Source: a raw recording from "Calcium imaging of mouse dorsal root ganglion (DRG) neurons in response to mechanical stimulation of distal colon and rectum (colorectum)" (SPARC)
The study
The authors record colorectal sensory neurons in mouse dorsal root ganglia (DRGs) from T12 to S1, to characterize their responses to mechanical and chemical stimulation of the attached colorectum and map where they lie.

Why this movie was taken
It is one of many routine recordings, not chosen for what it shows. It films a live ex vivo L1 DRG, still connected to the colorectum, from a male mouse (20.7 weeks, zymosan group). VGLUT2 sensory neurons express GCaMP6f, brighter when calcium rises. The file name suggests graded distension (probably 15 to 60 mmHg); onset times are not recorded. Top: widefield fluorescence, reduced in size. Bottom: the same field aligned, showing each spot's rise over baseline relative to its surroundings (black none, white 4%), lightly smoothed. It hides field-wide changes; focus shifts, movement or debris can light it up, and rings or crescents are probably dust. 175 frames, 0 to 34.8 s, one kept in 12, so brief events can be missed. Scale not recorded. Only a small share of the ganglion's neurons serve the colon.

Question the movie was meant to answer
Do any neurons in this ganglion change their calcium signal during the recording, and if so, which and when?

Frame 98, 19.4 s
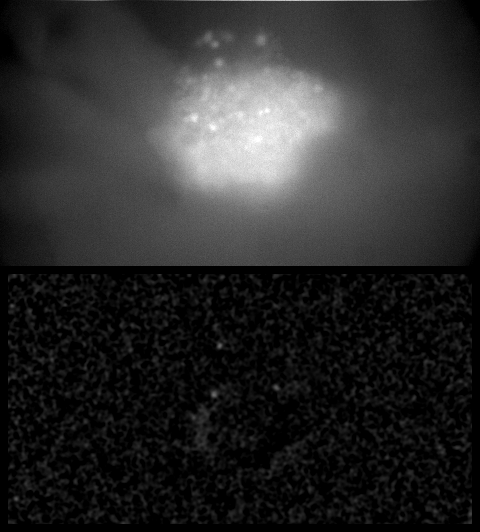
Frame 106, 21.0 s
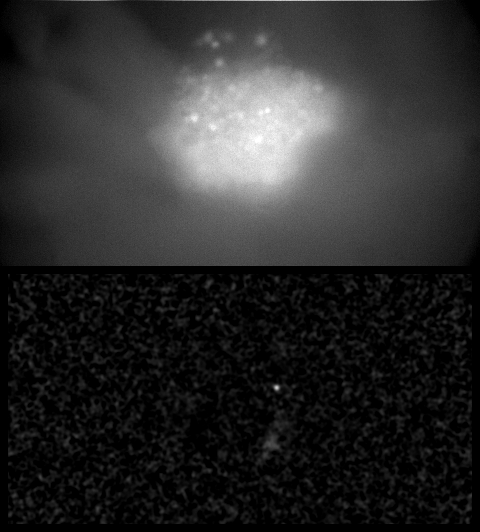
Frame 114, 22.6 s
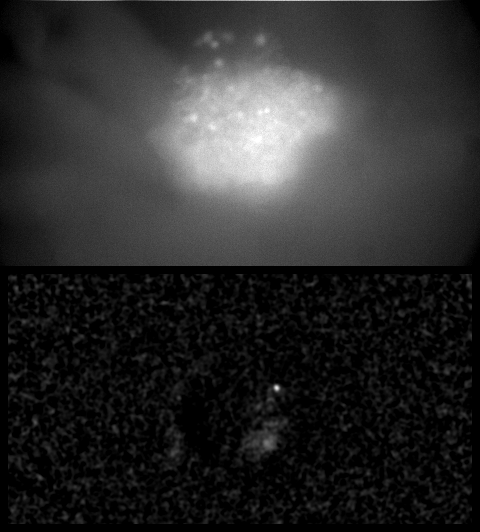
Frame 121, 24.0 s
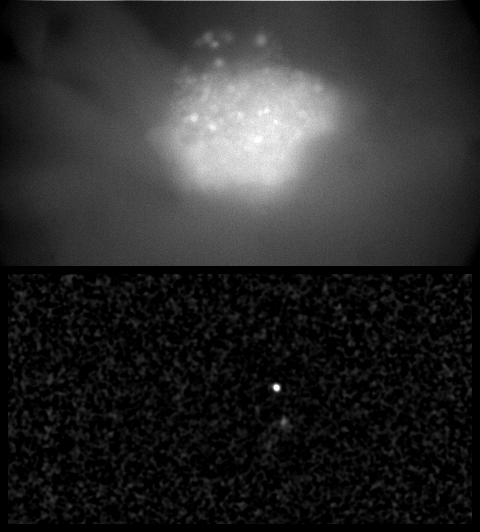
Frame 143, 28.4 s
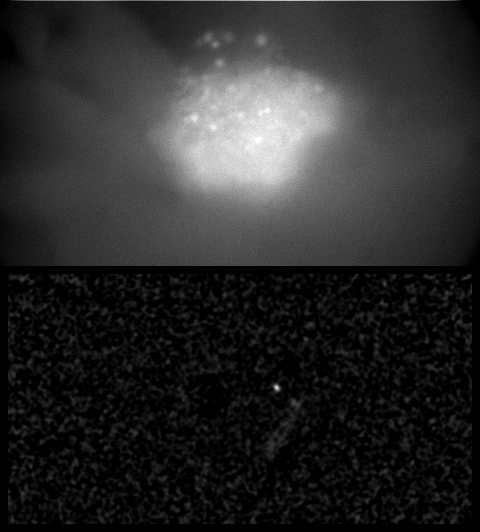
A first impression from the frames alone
One neuron fires in a waxing and waning series of bursts, the second far larger than the first, without full recovery between them. Seen: the soma emerges at 19.4 s, dims to about 22.4 s without reaching baseline, and rebounds at 22.6 s. It sits at the display ceiling from about 23 to 26 s (at least 8% in the raw fluorescence by the notes). It then falls in steps, rises again to a smaller peak near 30.6 to 30.8 s, and is near noise by 34.6 s. Known: GCaMP6f sums spikes above a few per second into a raised level. Inference: firing escalates then tapers over about 15 s. A simple adapting response to one step of stretch would be strongest at the start, so this suits growing or fluctuating gut tension, sensitization during the stimulus, or intrinsic bursting. The notes report brightening at this place in a shear recording too, so the cell may respond to more than one kind of stimulus or fire without any.

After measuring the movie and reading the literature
Gut sensory neuron brightens during three pressure steps
One nerve cell brightens three times, with peaks inside or at the end of three of the four gut-inflation steps inferred from tissue movement, so an ordinary response to the stimulus is more likely than self-generated bursting, but the timing match is too loose to prove it.

The neuron's signal is real; its cause is not proven. There is no pressure log, stimulus-free recording, nerve cut or repeat in this focal plane, and a test of tight locking to step edges came out no better than chance (2 of 8 transitions).

What is seen: one compact soma is quiet for 19 s, then brightens three times: 7-8% at 20.6 s, a plateau above 10% from 23.2 to 26 s, and about 6% at 30.6 s, without full recovery between. The signal is the same with and without alignment, motion alone predicts under 0.2%, and no other of 405 core sites exceeds 2.4%. The second peak is clipped by the 8-bit scale, but the unsaturated rim keeps the order second, first, third.

The first reader lacked a stimulus clock. The tissue supplies one. The ganglion shifts sideways in four flat steps of nearly 5 s with gaps just under 2 s, their heights almost proportional to 15, 30, 45 and 60 mmHg. That matches the published protocol. Displacement is measured; pressure is inferred.

Against that clock, the cell ignores step 1, comes on late in step 2, falls as step 2 is released, returns within 0.2 s of step 3 onset, and gives a smaller peak within step 4. Its drive is higher in steps than outside them (p = 0.006 over the full record, helped by the silent start; 0.04-0.06 from 15.8 s on). Incomplete recovery needs only slow calcium decay, fitted at 2-3 s. I therefore favour, at about 60%, a high-threshold stretch-sensitive afferent, a class the source paper defines.

Much speaks against it. The first response is 3.5 s late, the third 1-2 s late, the plateau falls 0.8 s before release, and drive stays high in two gaps. Eleven of twelve active sites in three staircase movies are not step-locked at p < 0.01, and some fire before any step. Chance spontaneous bursting keeps about 30%. A smaller response to the largest step could be adaptation, but the authors warn against reading firing from GCaMP size.

The same cell brightens once, by about 6%, near the start of the shear recording, slightly before measurable motion. The second distension run lies at another depth and cannot test repetition.

I rate this as probably the assay working as designed, in one cell. The useful by-product is that tissue displacement recovers likely stimulus times in three of four distension movies. Shuffled steps in this plane, with the pressure log and a stimulus-free run, would separate the explanations.

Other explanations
1. Spontaneous or intrinsic bursting that falls by chance near the steps, about 30%. For: 2 of 8 transitions matched; delays at steps 2 and 4; 11 of 12 active sites fail step-locking at p < 0.01, so much activity is not step-timed; (99,294) is active at 2.8-4 s, before any step; the Lyr2 cell at (130,312) is about 10% up at 0 s; in the shear movie our cell starts rising at 4.2-4.8 s, slightly before the motion I measure at 5.0 s. Against: 19 s of silence first, and the 20.6 and 22.6 s coincidences.
2. Reaction to gut contractions or local tension rather than imposed pressure, about 8%. It would explain the delays. No contraction record exists, and the displacement plateaus are flat.
3. Growing sensitization (the reader's suggestion): not needed, since imposed pressure appears to grow, and the smaller step 4 response speaks against it. Not separable here; it is counted within the main explanation.
4. Movement, focus or alignment artefact, about 2%: the signal does not scale with shift, is present unaligned, has a compact soma shape, and no other core site does it.

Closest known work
Nearest: PMC7991386 (opened). Same: rig, mouse line, ganglion levels and protocol; it defines cells responding only from 30 mmHg. Differs: classes only, no waxing-waning time course described in the text read. Left as new: only this one cell's delayed onset and its smaller signal at the largest step, neither shown to be caused by pressure.
PMC6513768 (opened in part): same staircase in L5-S1, with 18.2% of L6 cells high-threshold; fluorescence recovers in 1-2 s and summates above 0.5 Hz, which predicts incomplete recovery between steps. Differs: lumbosacral ganglia, and no size-versus-pressure analysis in the passages read.
PMC3791392 (title and abstract opening only): stretch-activated firing of mouse colonic spinal afferent endings; not the same measurement.
PMC7335803 and PMC2838514 were not available.

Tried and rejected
Motion artefact: simulation gives at most 0.17%. Focus: no matching sharpness change. Saturation as the cause of the second-peak-larger pattern: the unsaturated rim keeps the order. Tight locking to step edges: 2 of 8 transitions, not better than chance. Repeat in the Lyr2 distension movie: nothing at the matched place, but the plane differs (image correlation 0.92 versus 0.996 for the Lyr1 shear movie), and active Lyr2 cells are flat in the main movie, so this is not a real negative. The Lyr2 shear spot at (116,272) is about 5 pixels away after registration and probably another cell. Lyr1 and Lyr2 as two simultaneous planes of one run: rejected, the displacement times differ.

